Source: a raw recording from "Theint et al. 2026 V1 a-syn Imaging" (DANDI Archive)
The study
Lewy body dementias involve alpha-synuclein aggregates in cortical neurons and impaired visual perception. The authors inject primary visual cortex (V1) of Thy1-jRGECO1a mice with alpha-synuclein pre-formed fibrils, which seed aggregates, or a control solution, and image the awake mice through a cranial window over the following months, with and without visual stimuli.

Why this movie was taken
It is one of many repeated sessions, made to compare neuronal activity between treatments and over time. Mouse 329, awake and head-fixed before a black screen, 2 months after injection; the file does not say which injection it received. Two-photon imaging of upper-layer V1. Left: fluorescence of jRGECO1a, a red calcium indicator that brightens in neurons and their processes when they fire; it does not report aggregates. Right: same field, dF/F above each pixel's 30th percentile, black 0% to white +115%; faint flickering grain is photon noise. Acquired at 10 Hz, 4 raw frames averaged, so 0.4 s per frame; 150 frames, 0 to 59.6 s, an excerpt of a 3000-frame recording. Pixels 1.1 µm. Frames are rigidly aligned; motion in depth remains and bleaching is uncorrected. No stimulus is presented. The excerpt was not chosen for its content and may be uneventful.

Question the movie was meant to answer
Which neurons and processes, if any, show spontaneous calcium changes, when, how often, and how are they related in time?

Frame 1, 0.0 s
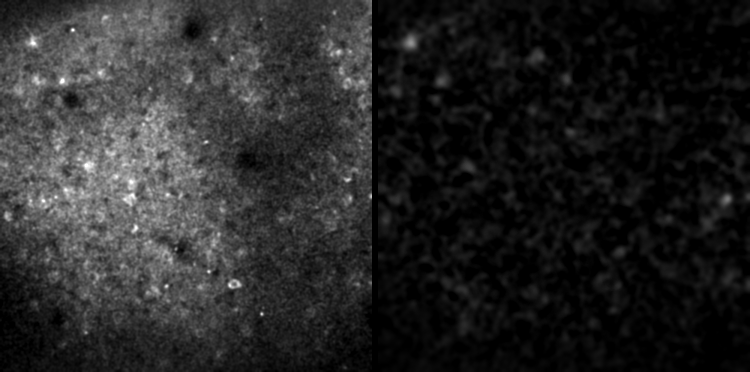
This is a patch of upper-layer primary visual cortex in an awake mouse, where pyramidal cell bodies sit in a dense neuropil of dendrites and axons. Thy1 typically drives expression in excitatory projection neurons, so most inhibitory cells and glia are probably unseen. When a neuron spikes, voltage-gated channels admit calcium, which binds jRGECO1a and brightens it; in other Thy1-jRGECO1a mice the signal halves within about 0.11 to 0.18 s [PMC6181368], so a brief burst should fill only one or two of these frames. With a black screen and no stimulus, activity must come from ongoing cortical and thalamic input and from arousal or movement. The wider study asks whether seeded alpha-synuclein alters this activity, but this animal's treatment is unknown.

The network is largely quiet now. Resting indicator fills a diffuse neuropil, with a few ring-like somata whose dark centres fit nuclear exclusion of the indicator; the larger dark patches are probably blood vessels. Only scattered small sites exceed baseline, chiefly one near a bright cell-like structure at the upper-left edge and one near the right margin. They may be weakly active somata or processes, but one frame cannot separate onset from decay. Many bright raw puncta show no matching rise, so brightness alone does not mean firing; some may be indicator accumulated in lysosomes, as reported for jRGECO1a elsewhere [PMC4846379].

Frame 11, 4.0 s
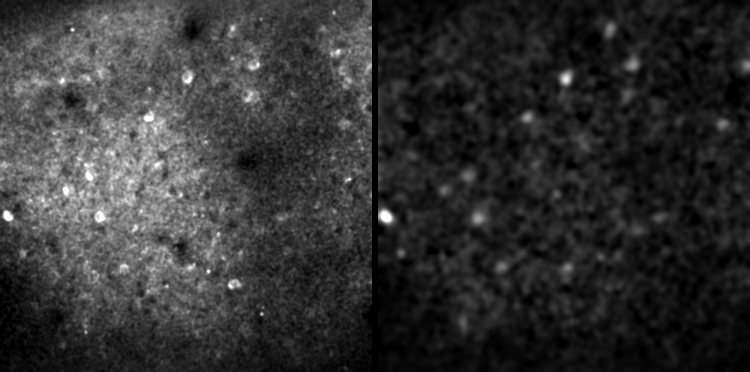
Several neurons have begun spiking, each on its own schedule, so the patch has moved from near silence to sparse, staggered activity. Two cell bodies, one at the left edge and one in the upper middle, rise by 0.8 s. The left-edge cell dips at 1.6 s, and both are strong from 2.0 to 3.2 s and still high at 4.0 s. Since jRGECO1a decays much faster than that, they probably fired repeated spikes rather than one. Other cells look briefer: one below the upper-middle cell peaks near 1.2 s, and another in the bright left neuropil is strong only at 2.0 s. A third, to the right of the edge cell, peaks at 2.8 to 3.2 s and still holds about half that rise at 4.0 s. A soma to the upper-middle cell's right first becomes strong at 3.6 s.

By 4.0 s weaker signals are scattered over many somata, with a faint neuropil rise of about 10% across the patch. That could reflect shared input, perhaps linked to arousal. The upper-left site seen at the start faded within 0.8 s, fitting a decaying transient.

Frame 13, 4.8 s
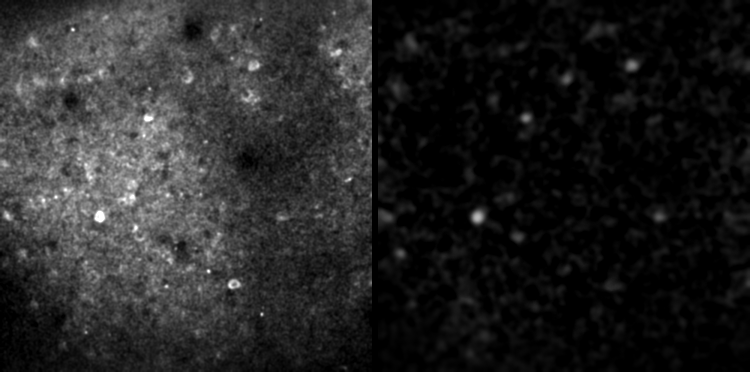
The brief cluster of firing peaks and then winds down, with neurons handing over rather than switching on together. The left-edge cell, strongest at 4.0 s, drops at 4.4 s and is approaching baseline by 4.8 s, and the upper-middle cell keeps fading. Both declines fit calcium being pumped out and buffered after spiking stops. Meanwhile a soma to the upper-middle cell's right peaks at 4.4 s, as does one in the left neuropil that is almost gone by 4.8 s. A cell below and right of it appears only at 4.4 s and fades at once, probably after a short burst. The soma right of the edge cell rises again at 4.4 s and is still strong at 4.8 s, so it probably fired more spikes.

The faint neuropil rise also subsides by 4.8 s, consistent with a shared input waning. Losing most of a signal within one or two frames is normal for this indicator. Vessels, small bright puncta and resting cell rings keep their places and contrast meanwhile, so these falls are probably real calcium decay rather than cells slipping out of focus.

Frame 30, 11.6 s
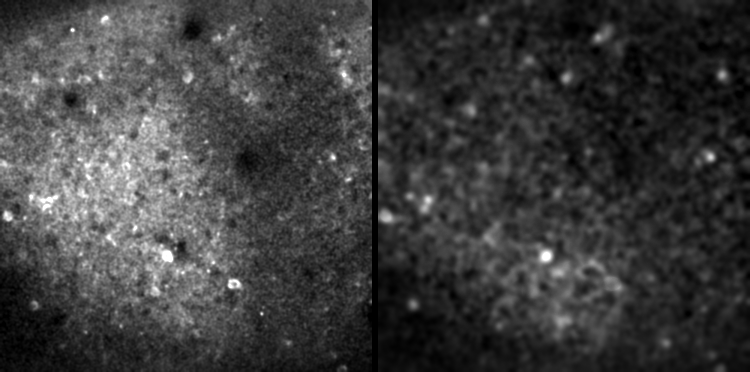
The network falls back to near silence and then enters a second, broader active episode. The soma right of the edge cell is near baseline by 5.2 s, as expected once its spiking stops. A few cells still fire alone in the lull: the upper-middle soma up to about 7 s, a crescent-shaped soma near the lower vessel at 6.4 to 7.6 s, and at 8.0 s the same left-neuropil soma that fired at 4.4 s. By 9.2 s nothing stands out.

By 10.4 s the left-edge and upper-middle cells are strongly active together again, as they were around 2 to 3 s, the upper-middle one starting first. Two joint episodes hint at shared input, but could be chance. As both decline, a soma beside the lower vessel is strongly active at 11.6 s, with weaker cells near the left edge and a one-frame burst near the right margin.

The neuropil also brightens, faintly at 10.4 s and by about 17% at 11.6 s, most in the lower centre. This probably reflects many weakly active dendrites and axons under common drive. Ring-shaped rises there suggest that somatic cytoplasm contributes.

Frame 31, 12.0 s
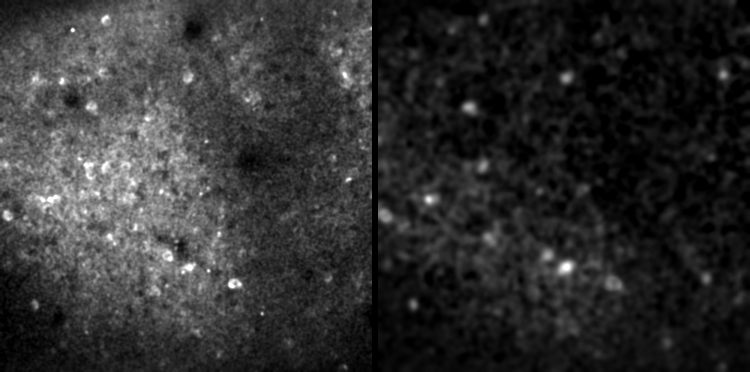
Firing passes from one neuron to its neighbour while the wider neuropil activity subsides. The soma beside the lower vessel loses almost half of its jRGECO1a rise within 0.4 s, as expected if its burst ended and calcium is being cleared. A cell just below and to its right, moderately raised at 11.6 s, becomes the strongest in the patch, so it probably fired a burst in this interval. This could reflect staggered responses to a common input; one sequence cannot show that the first cell drove the second.

The diffuse rise in the lower centre halves, making it brief, while the upper-middle and left-edge cells keep moderate signals. A soma in the upper left strengthens and another stands out in the left neuropil, as signals near the upper and right margins die away. The vessel, its neighbouring puncta and the bright resting ring beside these cells stay unchanged while the somata brighten and dim in place. The turnover is therefore probably a change in which neurons are firing, not in which are in focus.

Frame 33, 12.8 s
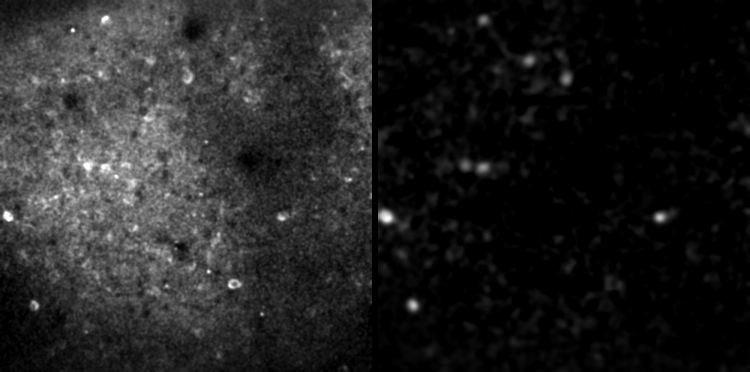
The broad episode breaks up into a few separately active neurons as the remaining neuropil signal disappears. The strongly active cell below the lower vessel falls to about a third by 12.4 s and is near baseline by 12.8 s, a stepwise decay that fits its burst ending. The vessel and bright ring beside it look the same throughout.

Other neurons rise meanwhile. The left-edge cell, present throughout, strengthens again by 12.8 s, probably from renewed spiking; a lower-left soma, also visible throughout, rises too. A soma well right of centre appears faintly at 12.4 s and is strong by 12.8 s, with a short extension that may be a proximal dendrite; it probably fired a burst. Two adjacent somata in the left neuropil stay raised together at 12.4 and 12.8 s, perhaps through shared input. A faint curved line near an upper soma at 12.8 s may be an active process, but one frame is weak evidence.

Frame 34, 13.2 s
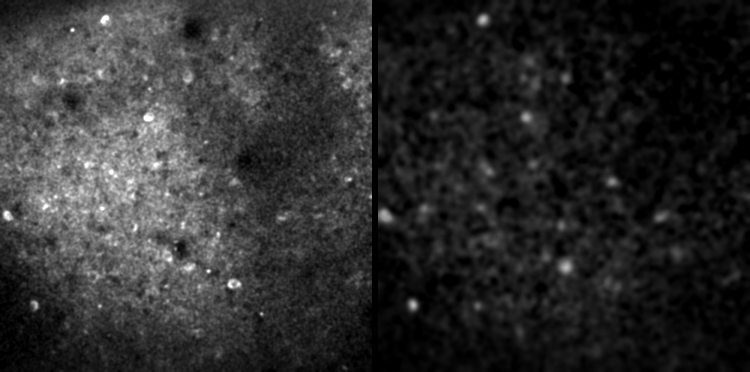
Several neurons fire again or newly within 0.4 s, so the active set is renewed rather than fading out. The cell below the lower vessel rises from near baseline to a strong signal, probably a second burst about a second after its first. The cell beside the vessel begins to rise again too. A soma in the upper central neuropil becomes prominent, probably by firing, since a dim ring marks its place between events. A different soma from the one seen at 12.8 s, nearer the centre and below the central vessel, has just begun to brighten.

The paired left-neuropil somata and the soma farther right of centre dim, as expected after short bursts, and the curved line is gone, leaving no support for an active process. The lower-left soma and one near the top left stay raised, and the left-edge cell declines.

The neuropil rises faintly, by about 7%, across the field, which could be weak shared input. Vessels and puncta hold their places and contrast, so tissue movement is a poor explanation for these changes.

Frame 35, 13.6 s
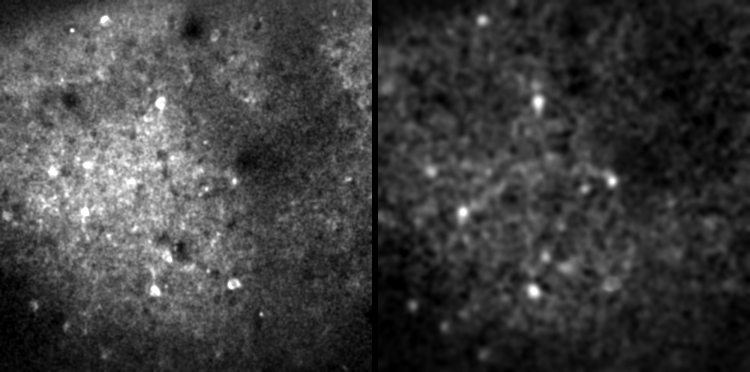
A group of neurons spread over more than 100 µm fires almost together, as the neuropil reaches its highest level so far, about 18% above baseline. Four somata, in the upper centre, two in the left neuropil and one below the lower vessel, go from baseline to strong signals within 0.4 s. The soma right of centre, which began at 13.2 s, doubles its rise. It lies nearer the central vessel than the cell seen at 12.8 s, so it is a different neuron. Shared input to a connected ensemble would explain such near-synchrony; coactive groups occur in mouse visual cortex without stimulation in other work [PMC8376248].

The soma below the lower vessel is pyramid-shaped with a thin ascending process, probably an apical dendrite carrying the same calcium rise. A line also runs from a left-neuropil soma toward the centre, likely another active neurite. Vessels, puncta and the bright resting ring stay where they were, so movement in depth is unlikely to have revealed these cells.

The soma beside the lower vessel bursts again and its neighbour stays raised, while the left-edge, lower-left and previous upper-central cells fade.

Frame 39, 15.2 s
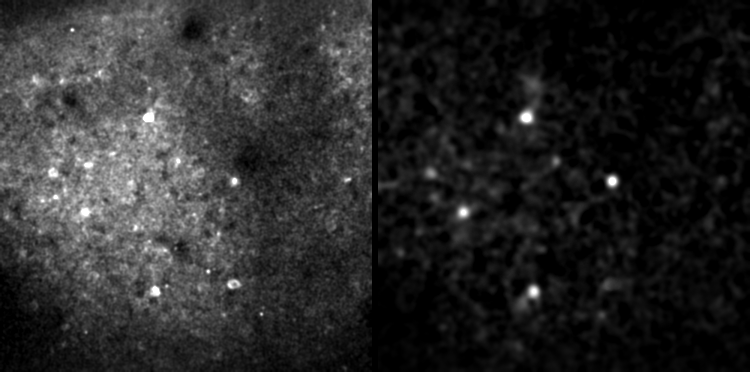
The ensemble that switched on at 13.6 s keeps firing while the neuropil around it quiets. The neuropil wanes over the next frames and is low by 15.2 s, as expected when a broad shared input stops. The soma right of centre, the lower left-neuropil soma and the pyramidal cell below the lower vessel stay near the top of the scale throughout. Because jRGECO1a would decay within a frame, they must keep spiking; the drive to these cells has probably become local or intrinsic. The process rising from the pyramidal cell stays visible, as an apical dendrite filled with calcium would.

A second left-neuropil soma peaks at 14.0 s and fades by 14.8 s, like a short burst, while its neighbour dips at 14.4 s and returns, probably with a second volley. The upper-centre soma halves at 14.4 s and is low by 14.8 s. The strong signal that then appears just below it belongs to the cell that also fired at 1.2 and 13.2 s, so one neighbour takes over from the other. The line beside the left-neuropil soma lasts until 14.4 s and then fades, which favours a real active neurite.

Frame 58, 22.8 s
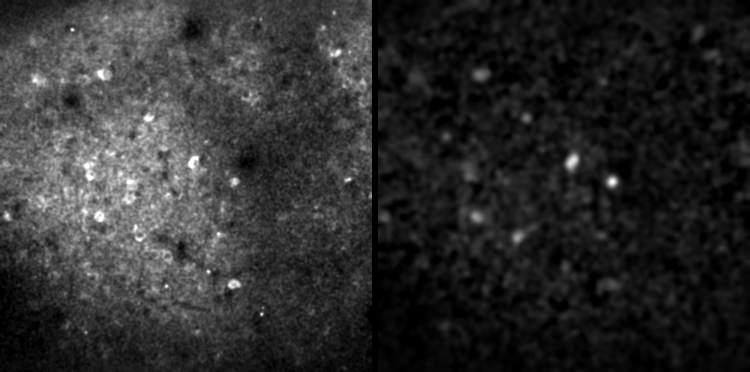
The ensemble fires for about six seconds and then stops, leaving a near-silent lull before a few neurons restart. Its members wax and wane together. The soma right of centre, the lower left-neuropil soma and the pyramidal cell below the lower vessel all dip between 16.0 and 17.2 s. They recover by 17.6 to 18.0 s and then fade to near baseline by about 20.8 s. Cells this far apart varying together, while resting structure around them is unchanged, fits shared or recurrent excitation.

A soma right of the lower vessel is bright only near 17.6 s, fitting a short burst. At 19.6 to 20.4 s several other cells flash briefly, including the crescent-shaped soma near the lower vessel and one at the left edge, with a faint neuropil rise. By 21.6 s the neuropil is at its quietest, while ring-shaped somata in the upper right are plain in the raw image with little rise, so they are probably resting cells.

The right-of-centre cell fires again by 22.4 s. At 22.8 s a ring-shaped soma near the central vessel joins it, with a weaker one whose short extension is probably a proximal dendrite.

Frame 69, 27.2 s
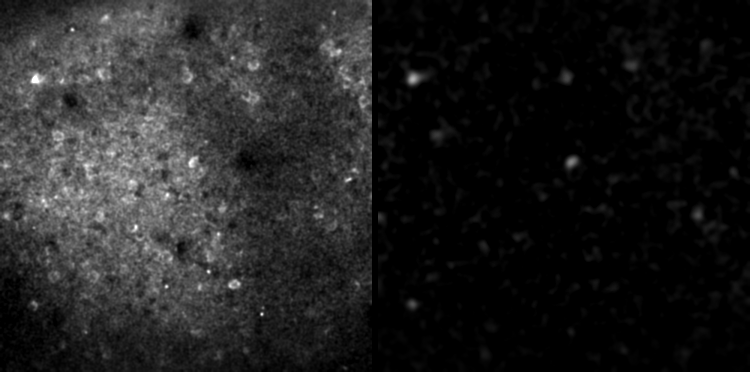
Activity stays sparse and mostly brief, with no broad episode like those of the first 20 s. The soma right of the lower vessel is intense at 23.2 to 23.6 s, joined by one farther below at 23.6 to 24.0 s. Both are weak by 24.4 s, as if two short bursts nearly coincided and their calcium was then cleared. The first is the cell that was bright at 17.6 s, so it fires repeatedly. The upper of two adjacent ring-shaped somata in the left neuropil bursts for a single frame at 23.2 s.

The soma near the central vessel drops sharply at 23.6 s and recovers partly by 24.0 s, while the vessel and puncta beside it stay the same. It is barely visible at rest, so this is probably a gap in its firing. In the left neuropil, the raised signal at 24.8 s belongs to a neighbour of the soma seen at 22.8 and 25.6 s, not to one continuously active cell.

An upper-left soma brightens strongly at 26.8 s and is already falling at 27.2 s, when the neuropil is almost silent. It was visible beforehand, so this is probably a new burst. The bright lower-centre ring, modestly raised near 23.2 s, is now close to rest, so its brightness mostly reflects abundant indicator.

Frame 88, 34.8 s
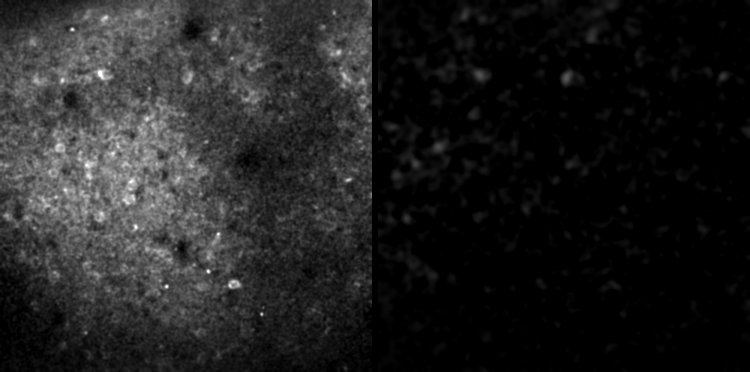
The patch stays sparse until about 31 s, then enters a weaker active episode that has largely ended by 34.8 s. The upper-left soma returns to baseline by about 28 s but stays visible at lower brightness, supporting a real burst just before 27.2 s. The soma near the central vessel fades too, as expected once it stops firing, and a right-margin soma gives a brief strong burst at 28.0 s.

From 31.6 s several neurons fire within a few seconds. A left-neuropil soma peaks at 32.0 s, an upper-right soma is intense at 32.0 to 32.4 s, and a lower one is raised at 32.4 s and gone by 33.6 s. A lower-left soma is then strong at 33.6 to 34.0 s, with weaker rises in an upper-left soma at 33.6 s and in the upper-middle cell. The upper-right signal shifts by about a cell width by 33.6 s, so a neighbour probably takes over there. These cells brighten and dim in place without any change in the resting structure around them, so they probably fired in turn.

The faint neuropil rise over the same seconds, gone by 34.8 s, could be weak shared input.

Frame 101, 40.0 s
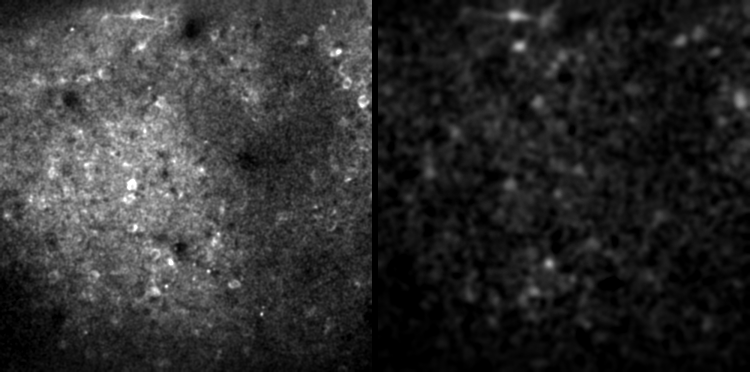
Firing stays sparse and staggered until about 39 s, then the neuropil rises and an elongated neuron lights up together with its processes. The soma beside the central vessel is intense at 35.6 s, half as bright at 36.0 s and near baseline by the nearly silent 36.4 s, a stepwise fall that fits a short burst. The lower of two adjacent ring-shaped somata in the left neuropil is visible at 34.8 s, raised from 38.4 to 39.6 s, and dimmer but still outlined at 40.0 s. It therefore probably fired for about a second. A neighbour is bright only at 38.4 s, and a ring-shaped soma at the right margin peaks at 39.6 s.

The elongated cell at the upper edge is faint at 39.6 s and strong by 40.0 s, and a process extending from each end brightens with the soma. Nearby vessels and puncta are unchanged, so calcium has probably entered soma and dendrites together as spikes spread back into them. By 40.0 s the neuropil rises across much of the patch by about 8%, fitting common input to many dendrites and axons.

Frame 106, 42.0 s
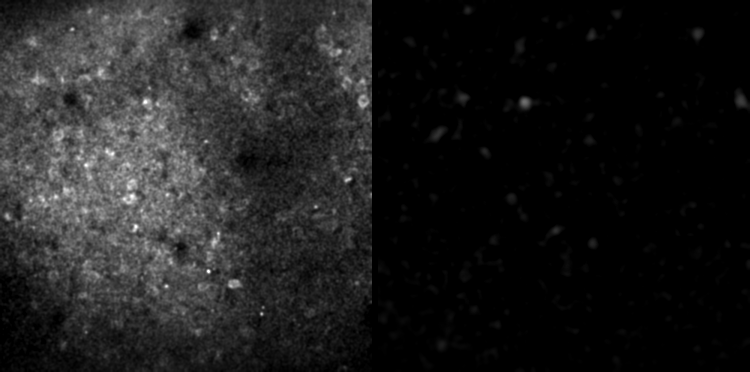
One left-neuropil neuron, the lower of two adjacent somata, fires the clearest burst of this interval, while the neuropil rise of 40.0 s ends. It is outlined at 40.0 and 40.4 s with little rise, becomes intense at 40.8 s and remains visible but dimmer at 41.2 s, so calcium entry explains the jump. Its fall to less than half within 0.4 s fits a burst that stopped abruptly, given how fast this indicator decays.

The neuropil falls by 40.4 s, partly returns by 41.2 to 41.6 s, and is nearly silent at 42.0 s. Calcium in dendrites and axons can clear within a frame, so these may be two brief waves of common input. The elongated upper-edge cell and its processes halve at 40.4 s and are largely gone by 40.8 s, together, as expected if one burst filled them. A cluster of left-neuropil somata is raised only at 41.6 s, along with upper-right and right-margin cells, fitting short bursts during the second wave. A soma near the lower margin, already raised at 40.8 s, peaks at 41.2 s and largely fades by 41.6 s, probably another short burst.

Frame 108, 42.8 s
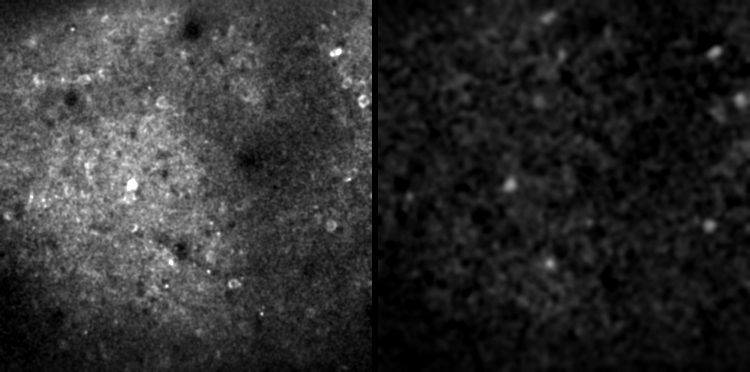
Neuropil activity returns in a broad wave, and one left-neuropil neuron fires with it. From near silence at 42.0 s, a faint rise appears at 42.4 s, mainly around the lower vessel, and covers most of the patch by 42.8 s at about 8%. Shared input to many dendrites and axons would do this.

The upper of the two adjacent left-neuropil somata is faintly outlined before it becomes strong at 42.8 s, while its neighbour, which burst at 40.8 s, shows little rise. That contrast between close cells favours a spike burst in one of them. An upper-right soma, also visible beforehand, brightens similarly. A soma beside the lower vessel rises weakly at 42.4 s and more clearly by 42.8 s, and a ring-shaped soma near the right margin rises with it. These cells probably fired on the same wave, since the vessels and puncta around them have not changed.

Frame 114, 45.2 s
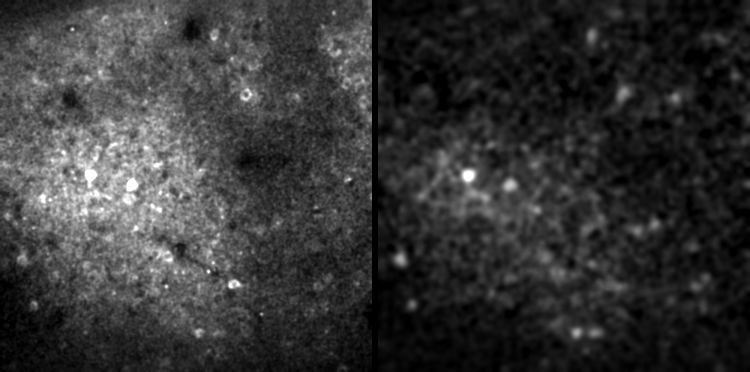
Two left-neuropil neurons probably burst together as local activity rebuilds after a brief lull. The broad neuropil rise from 42.8 s is largely gone by 43.2 s and near silence follows at 43.6 s, so that wave was short. The upper of the adjacent somata dims by 43.2 s but stays outlined, supporting a burst that ended. At 44.0 s the upper-middle and left-edge cells fire together, as they did at 2 to 4 s and 10 to 13 s. A soma beside the upper vessel and one in the left neuropil fire with them. All decline by 44.4 s, as after short bursts. A third joint episode makes shared input to this pair more likely than chance.

By 45.2 s the upper adjacent soma brightens again, probably a second burst 2.4 s after that at 42.8 s. A neuron to its left, faintly raised at 44.4 s and moderately at 44.8 s, becomes the most intense in the patch, fitting accelerating spiking, with a short process below it also bright. Surrounding neuropil rises too, more than elsewhere, with thin streaks that are probably active neurites, suggesting shared local input. Two somata near the lower margin stay raised from 44.8 s, probably firing as well.

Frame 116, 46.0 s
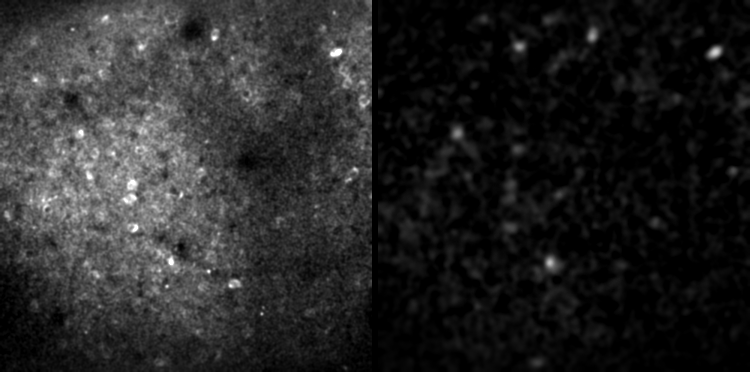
Two left-neuropil neurons finish their bursts and the activity around them shuts off. The leftmost drops from intense at 45.2 s to about half at 45.6 s and is close to baseline by 46.0 s, still faintly outlined. That stepwise fall fits calcium being cleared after spiking stopped. The upper of the adjacent somata largely holds its signal at 45.6 s, probably through a few more spikes, then dims while its ring stays visible, which supports another real burst. Neuropil and the streaks fade over the same 0.8 s, consistent with brief shared local input ending.

A few other neurons now take over. An upper-right soma, outlined beforehand, becomes intense only at 46.0 s, probably a new burst, and a soma beside the lower vessel, also outlined earlier, strengthens over both frames. The ring-shaped upper-middle soma seen at 45.2 s falls back as other upper somata rise. Vessels and puncta are unchanged, so this turnover is probably firing moving between cells.

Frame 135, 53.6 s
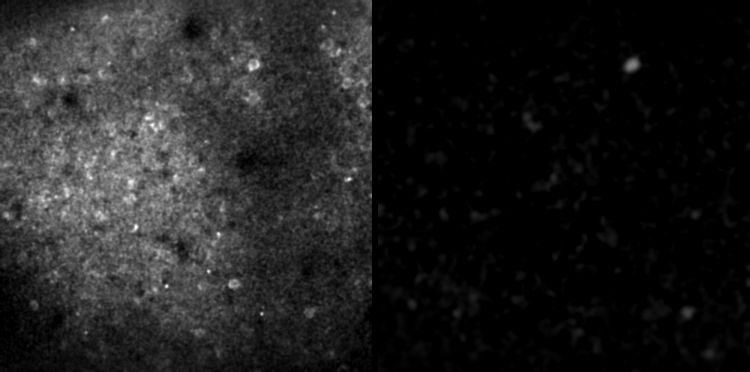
The patch is sparsely active between two group events. At 47.6 s a broad neuropil rise of about 10% lasts one frame. A soma below and left of the upper vessel, the one beside the central vessel and several left-neuropil cells flash with it, fitting a short shared input.

The upper of the two adjacent left-neuropil neurons bursts again: little raised at 48.4 s, intense from 49.6 to 50.0 s and low but ringed by 50.8 s. Its neighbour does the reverse, modestly raised at 47.2 to 48.4 s, low during that burst and up again at 50.8 s. That contrast fits independent spiking. Around 50.4 s an upper-right soma, a lower-left ring-shaped soma and one at the lower edge peak together. The lower-left one declines by 52.4 s, the lower-edge one by 51.6 s, and the upper-right one bursts again at 52.0 s.

By 53.6 s the neuropil is almost silent and only a soma in the upper right-centre is strong, declining from a peak at 53.2 s. It keeps a dim ring at rest, so it probably fired a short burst in an otherwise quiet network.

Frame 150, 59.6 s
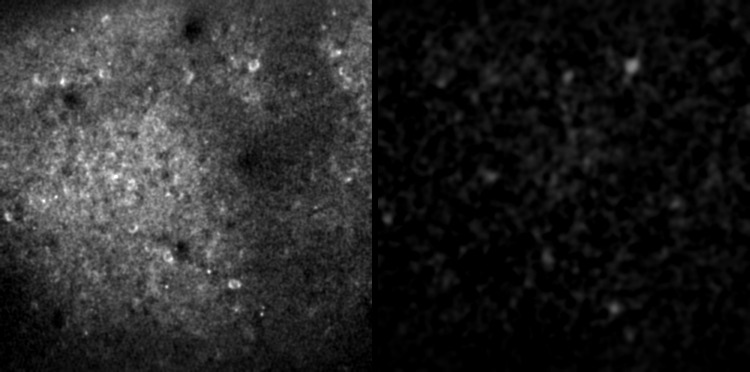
The patch ends as it has mostly run, with a few neurons firing briefly, some of them in recurring company. At 54.4 to 54.8 s the upper-right and lower-edge somata that peaked together near 50.4 s are active together again, which hints at common input. The lower of the two adjacent left-neuropil somata is intense at 55.6 and 56.0 s and by 56.8 s is still ringed but barely raised, as expected if spiking stopped and calcium was cleared. A thin bright line reaches it from the left at 56.4 s, probably an active neurite.

At 58.4 s the upper-middle and left-edge cells are raised together, as at 44.0 s, with one at the right margin, while the neuropil is nearly silent. The pair therefore does not need a network-wide wave to fire together. All three stay outlined at 59.6 s as their signals fall.

The upper right-centre soma falls silent after 53.6 s and fires again at 56.8 s, together with a ring-shaped neighbour, and at 59.6 s. Weak neuropil rises at 54.4, 56.8 and 59.6 s could reflect slight shared input. The bright ring in the lower centre rises modestly around 56 to 57 s and otherwise stays near rest.

